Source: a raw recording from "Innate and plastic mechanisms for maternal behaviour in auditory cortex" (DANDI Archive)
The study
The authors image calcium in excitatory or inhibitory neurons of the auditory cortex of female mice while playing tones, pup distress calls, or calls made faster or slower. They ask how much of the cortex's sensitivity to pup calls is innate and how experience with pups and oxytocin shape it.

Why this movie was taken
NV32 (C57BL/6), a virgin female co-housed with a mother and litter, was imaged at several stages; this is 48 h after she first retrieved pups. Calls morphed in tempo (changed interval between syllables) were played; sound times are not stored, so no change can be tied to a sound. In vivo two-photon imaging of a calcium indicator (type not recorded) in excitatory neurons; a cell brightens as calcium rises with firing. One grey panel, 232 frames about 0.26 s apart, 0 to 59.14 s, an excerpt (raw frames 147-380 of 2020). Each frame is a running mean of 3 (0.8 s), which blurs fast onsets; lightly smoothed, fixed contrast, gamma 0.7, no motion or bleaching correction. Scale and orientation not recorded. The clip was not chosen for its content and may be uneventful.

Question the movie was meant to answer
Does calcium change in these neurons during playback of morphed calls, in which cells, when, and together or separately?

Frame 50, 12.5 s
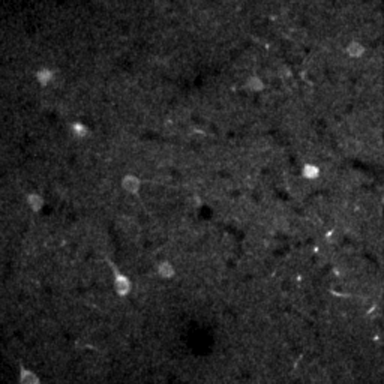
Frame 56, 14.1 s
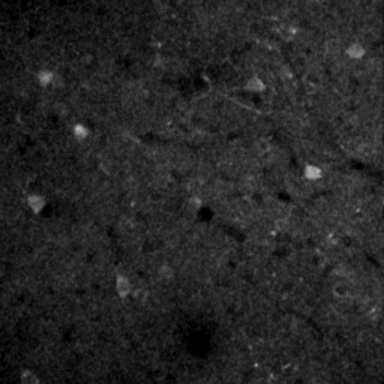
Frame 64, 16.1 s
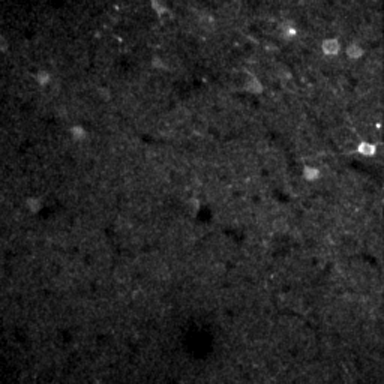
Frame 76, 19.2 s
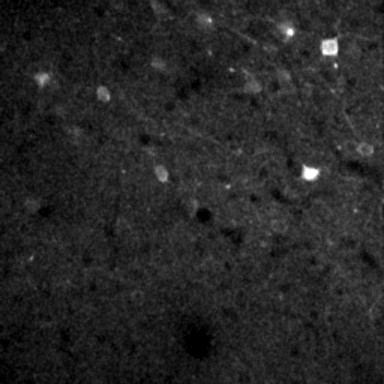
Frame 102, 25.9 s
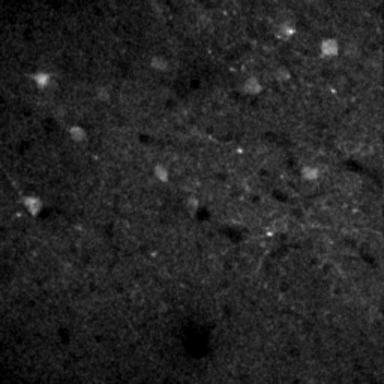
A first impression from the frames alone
The nucleus lights after the cytoplasm and stays filled as the neuron dims. Seen: the square neuron is a bright rim around a darker centre at 16.1 to 16.9 s. It fills during the long burst at 20 to 23 s and is an almost uniform block at 25.3 to 25.9 s, when its overall brightness is again moderate. The sequence repeats: rim brighter than centre at 40.5 to 40.7 s, filled at 42.2 to 43.8 s. The angular neuron goes from ring at 11.8 s to filled at 12.5 s, though tissue motion weakens that case, and the low ring neuron partly fills after 38.7 s. Comparing moderate brightness on the way up and on the way down argues against display saturation alone. Known: somatic calcium can spread into the nucleus with a delay, and nuclear indicator reports it. Inference: these cells carry some indicator in the nucleus, and long bursts load it. Nuclear calcium is linked to activity-dependent transcription, so this would matter in an animal that recently learned to retrieve. It would also make whole-soma traces look slower than the firing.

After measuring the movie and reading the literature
Cell centres brighten late and dim late
In 55 of 62 measured cells from five recordings the middle of the cell body stayed relatively brighter while the cell dimmed than while it brightened, probably because calcium signals in the nucleus lag slightly, which is an expected property of such imaging and has not been tied to learning about pups.

The first reader saw bright rims around dark centres become filled as neurons dimmed, and proposed that long bursts load calcium into the nucleus. No nuclear stain, depth stack, raw frames, indicator name or pup-naive movie was available, so the compartment, the cause and any learning link remain untested.

The pattern itself is present in two of the three named cells. In the square neuron the centre/rim ratio is 0.76-0.81 on the way up and 1.39 at the same rim brightness on the way down. The low ring neuron goes from 0.46 to 0.79 and starts low again, 0.46, at its next event (images). The solid white block at 20-23 s is clipping. The angular neuron changes during tissue drift and shows nothing in still frames.

At matched rim brightness, 13 of 14 cells in this movie and 55 of 62 cells in five movies from four mice have a relatively brighter centre when falling. Three of five other movies are clear, a fourth is borderline (p=0.055) and the fifth has only three cells. Among ring-like cells 11 of 12 agree (counted). Four of four cells tested exceed a centre that follows the rim instantaneously, though one, the right ring cell, loses the effect in still frames.

Against this, only 41 of 65 cells exceed both comparisons between halves of their own rim, and the ratio correlates with tissue shift in several cells. The effect is modest, usually 10-15% in ratio, and the correlation lag is below one frame.

Could processing create it? The three-frame mean and the smoothing are linear and act equally on rim and centre, so they blur timing but should not by themselves produce hysteresis. Clipping could, and clipped frames were dropped. Uncorrected depth motion could in individual cells. The excerpt covers 234 of 2020 raw frames, so longer-term stability is unknown.

The best explanation, about 70%, is a smoothed nuclear calcium signal. A faster edge signal is the main rival. Loading by long bursts is only suggestive: the rank correlation with recent activity is positive in 46 of 59 cells, median 0.26.

The source paper could not be opened. The nearest paper I opened, PMC9699699, reports slower events in nucleus-filled cortical neurons in vivo; PMC4244806 reports slower nuclear GCaMP3; PMC1950097 found no measurable delay at the nuclear envelope. What is left as new is a within-cell measurement of an expected property, useful mainly as a caution that whole-soma traces may mix faster and slower parts.

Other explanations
1. Faster signal at the soma edge (submembrane cytoplasm or adjoining neuropil) making the rim lead without a nuclear signal: about 15%. Not excluded in cells with no visible nucleus; less natural in the low ring, where the dark centre itself fills, and 11/12 ring-like cells agree. The rim-half result (41/65) shows that other within-cell differences of similar size exist.
2. Depth or lateral motion: about 7% as the general cause. Square, low ring and mid cells are unchanged in still frames (0.23, 0.35, 0.16). It can account for the angular cell (about 0) and the right ring cell (0.01), whose shift regression weights (-0.19, -0.26) match or exceed the rise term (-0.20). Rigid alignment cannot remove depth shifts.
3. Display clipping: about 3%. Clipped frames dropped and levels matched; but up to 3% clipped pixels were tolerated. It does explain the white block at 20-23 s.
4. Out-of-focus cytoplasm over and under the nucleus: about 3% alone. Explains why the centre brightens, but predicts instantaneous scaling, exceeded in 4/4 cells tested.
5. Different indicator amount or binding kinetics in the two compartments, without calcium lag: not separable from the favoured reading here; about 2% if nuclear indicator is not involved. Purely level-dependent saturation is argued against by level matching.

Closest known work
NEAREST OPENED: PMC9699699 (GCaMP-X, passages read). Same: in vivo two-photon imaging of cortex, nucleus-filled versus nucleus-excluded GCaMP neurons; prolonged GCaMP6m expression gives wider events and slower on/off rates. Differs: compares neurons and attributes this to indicator harm; no rim/centre timing within a cell in the passages read.
PMC4244806 (nuclear GCaMP3, passages read): nuclear-targeted indicator about 2x slower than non-nuclear; differs: targeted probe, cultured neurons and zebrafish.
PMC1950097 (Eder and Bading, passages read): somatic calcium enters hippocampal nuclei; differs: uncaging in vitro, and NO measurable delay at the envelope, which counts against a long barrier delay.
PMC4177405 (Thy1-GCaMP6, passages read): about 5% filled nuclei in AAV tissue, excluded; no rim/centre kinetics.
PMC2262942 (GCaMP2, passages read): indicator kinetics; no nuclear delay in the passages.
PMC3777791: tried, not in collection.
LEFT AS NEW: only the within-cell, level-matched rim/centre hysteresis in spontaneous or sound-period activity of auditory cortex neurons; I found no identical analysis.

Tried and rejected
Checks were mis-centred crops, unused. A check failed (missing module). First segmentation failed; replaced in a check, where two cells (ring69, c173) still failed. Sub-frame cross-correlation lag is weak alone; level-matched hysteresis preferred. Angular cell rejected as independent evidence (drift). Fits where the rim-half control did as well or better than the centre: left pyramidal cell (0.58 vs 0.44) and c162 (0.11 vs 0.07). Cells going the other way: one in the main movie (-0.03), four in NV54, two in NV36, one in the NV32 prototype clip. One NV32 24 h value (1.90) probably comes from a ratio floor in a dim centre, counted as positive. My first draft argued that the wide occurrence spoke against a learning link; withdrawn, since all animals were pup-experienced. Searches in checks found no matching in vivo rim/centre analysis.

